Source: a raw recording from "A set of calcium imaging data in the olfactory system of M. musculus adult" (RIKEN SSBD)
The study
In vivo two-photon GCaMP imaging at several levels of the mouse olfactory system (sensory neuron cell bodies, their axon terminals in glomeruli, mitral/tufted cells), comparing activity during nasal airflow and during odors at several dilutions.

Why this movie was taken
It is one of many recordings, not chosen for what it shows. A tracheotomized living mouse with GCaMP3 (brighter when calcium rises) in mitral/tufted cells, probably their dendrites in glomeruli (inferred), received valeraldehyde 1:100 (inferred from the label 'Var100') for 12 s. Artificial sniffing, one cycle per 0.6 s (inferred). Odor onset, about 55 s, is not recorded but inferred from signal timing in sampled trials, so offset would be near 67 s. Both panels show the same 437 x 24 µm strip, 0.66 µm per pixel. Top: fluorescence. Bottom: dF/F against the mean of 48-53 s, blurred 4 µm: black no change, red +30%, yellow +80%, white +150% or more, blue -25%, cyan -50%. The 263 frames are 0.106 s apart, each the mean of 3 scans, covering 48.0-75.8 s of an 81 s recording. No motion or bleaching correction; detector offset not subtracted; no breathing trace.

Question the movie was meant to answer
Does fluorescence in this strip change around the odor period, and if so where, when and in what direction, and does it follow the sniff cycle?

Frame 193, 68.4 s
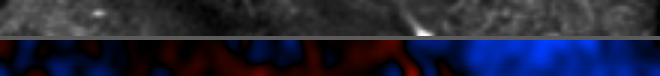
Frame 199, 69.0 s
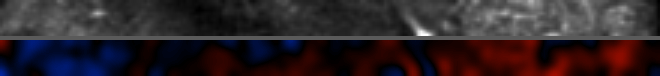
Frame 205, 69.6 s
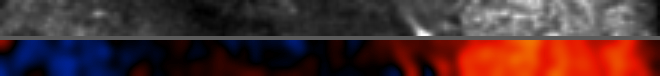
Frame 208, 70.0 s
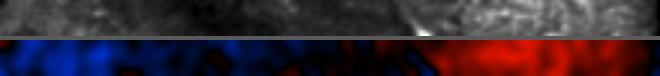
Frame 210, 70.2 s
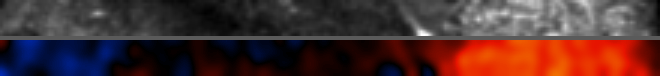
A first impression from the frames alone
Sniff-by-sniff post-odor overshoot, larger and longer than the odor response itself. Seen: after about 12 s below its mean, this group restarts at 68.4 s. It climbs over successive sniffs to crests of about 70-75% above its pre-odor mean, against about 45% in the initial odor burst, and is still pulsing at 75.8 s, nearly 9 s after the inferred offset. Known: simple post-inhibitory rebound is usually brief, and plain return of airflow drive should give pulses of about 10%. Inference: a high-affinity glomerulus may be excited only within a window of odor concentration, crossed quickly at onset and slowly as odor washes out. Disinhibition or potentiated sensory release after odor could also do this. The window idea would link the onset burst, the silence and the overshoot in one cause.

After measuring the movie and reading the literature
Silenced glomerulus pulses harder after strong odor ends
In four of four repeat recordings of one strip of one mouse's olfactory bulb, a glomerulus-like patch answered a strong odor with a burst of about a second, fell silent until the odor ended, and then pulsed with each artificial sniff about twice as strongly as before odor until the clip stopped some seven seconds later; a similar burst, silence and rebound is already published for another odor.

The tests that would settle the cause come first, because none can be run here: lower dilutions, axon terminals, a measured odor washout and blank-valve trials were not among the movies offered.

What is seen, in 4 of 4 repeat trials of one patch in one strip: the patch pulses with each 0.6 s sniff before odor, bursts at about 55 s, is below baseline by about 56.5 s, and then sits near -0.25 dF/F with its sniff pulses almost gone (0.17 to 0.02). It restarts at about 68 s and pulses with twice the pre-odor size until the clip ends. Its area is 5 to 9 times that of the burst within the clip. Crests exceed the burst in 4 of 4, but the sniff-averaged level clearly does so in only 2 of 4, so 'larger' holds for crests and 'longer' holds generally. Detrended pulse size and mean both build over several sniffs, reaching a plateau in about 2 and 4 s; I withdraw an earlier reading of mine that pulses were full size almost at once.

Could processing make it? Unlikely. Averaging three scans (0.106 s) and blurring by 4 um would only soften pulses, and the gray panel, which is not normalised to baseline, shows the same overshoot. Baseline choice does not matter: the pre-odor sniff mean is flat to within 0.005 per s. Displacement is at most about one pixel; other regions stay near zero or go slightly negative. The excerpt does hide the end: total duration is unknown.

Why? The nearest known result, PMC11633753 (opened), has the same sequence in the glomerulus most sensitive to ethyl tiglate, with a rebound of 1.35 dF/F; its authors found the adaptation in sensory axon terminals and modelled it as sensory neurons too depolarized to fire. I hold this likely here (about 65%), by analogy. It would turn the first reader's concentration window into a known sensory-neuron mechanism. The slow decline after 72.3 s in 4 of 4 fits waning odor but is small, and bleaching may contribute. Release from bulbar inhibition (about 22%) remains open: PMC13066794 reports rebound in suppressed glomeruli, and the left region moves in opposition. A brief intrinsic rebound is disfavoured by the build-up.

The source paper was not found in the open collection; only the record was read, and the file label suggests a figure there may plot this.

What is left as new is small: a sniff-resolved view of loss and doubling of airflow pulses without a consistent phase shift, for valeraldehyde, in one patch.

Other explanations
1. Bulbar release from inhibition or lingering disinhibition (about 22%, untested). For: PMC13066794 reports rebound excitation in glomeruli suppressed during odor and suggests released inhibition; here the left region, excited during odor, falls to -0.06 to -0.07 while the patch overshoots (4 of 4), though bleaching could cause part of that fall. Against: simple release need not start with a burst. Output-cell dendrites alone cannot separate this from sensory block. Needs axon-terminal imaging.
2. Strengthened sensory release or drive after rest (about 8%, untested). For: pulses doubled at unchanged phase. Against: modulation is small at restart and builds over about 2 s, whereas rested synapses would favour the first sniffs. Needs terminal and glutamate imaging.
3. Brief intrinsic post-inhibitory rebound of mitral/tufted cells (<3%). Against: in 4 of 4 trials it builds for about 4 s and lasts >3 s more.
4. Valve artefact or contaminated line giving a second stimulus after offset (about 2%). Needs blank-valve trials; not offered.
5. Imaging or processing artefact (<1%): see controls in the full report.

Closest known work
PMC11633753 (opened; Sci Adv 2024): nearest. Same: two-photon GCaMP in mitral/tufted dendrites; in the most sensitive glomerulus a strong odor gives a burst, a fall below baseline and a delayed large rebound (1.35 dF/F, N = 9) after it; the adaptation is in axon terminals, and a model attributes the sequence, rebound included, to sensory-neuron depolarization block. Differs: ethyl tiglate, GCaMP6f, urethane; artificial sniffing and sniff-by-sniff rebound analysis not found in the passages read. Left as new: only the sniff-resolved detail (airflow pulses nearly lost, then doubled at unchanged phase) for valeraldehyde in one patch.
PMC13066794 (opened; iScience 2026): mouse mitral/tufted OFF responses anticorrelated with ON responses, long-lasting, including rebound after suppression. Differs: awake, 5 s odors; released inhibition suggested.
PMC11908152 (opened; preprint 2025): nearly half of mitral/tufted glomeruli have increasing-then-decreasing dose curves, linked to sensitivity and attributed to inhibition. Post-odor overshoot not found in the passages read.
PMC8059884 (opened): mitral/tufted suppression nearly always accompanied by suppressed glutamate input. No overshoot found in the passages read.
PMC5719977: abstract opening only. PMC9757753: cited in PMC11633753, not openable.

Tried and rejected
My own first claim that pulses reach full size within 2-3 sniffs: rejected after detrending. Motion, focus, saturation, duplicated frames, global gain: checked and rejected. Several units with different timing: in the main movie three sub-regions have near-identical modulation and phase. Phase shift as a marker of odor-driven pulses: not consistent (-6 to +12 deg). Brief post-inhibitory rebound: rejected from the build-up. Absolute dF/F is not trusted because detector offset was not subtracted; comparisons are within the same pixels.

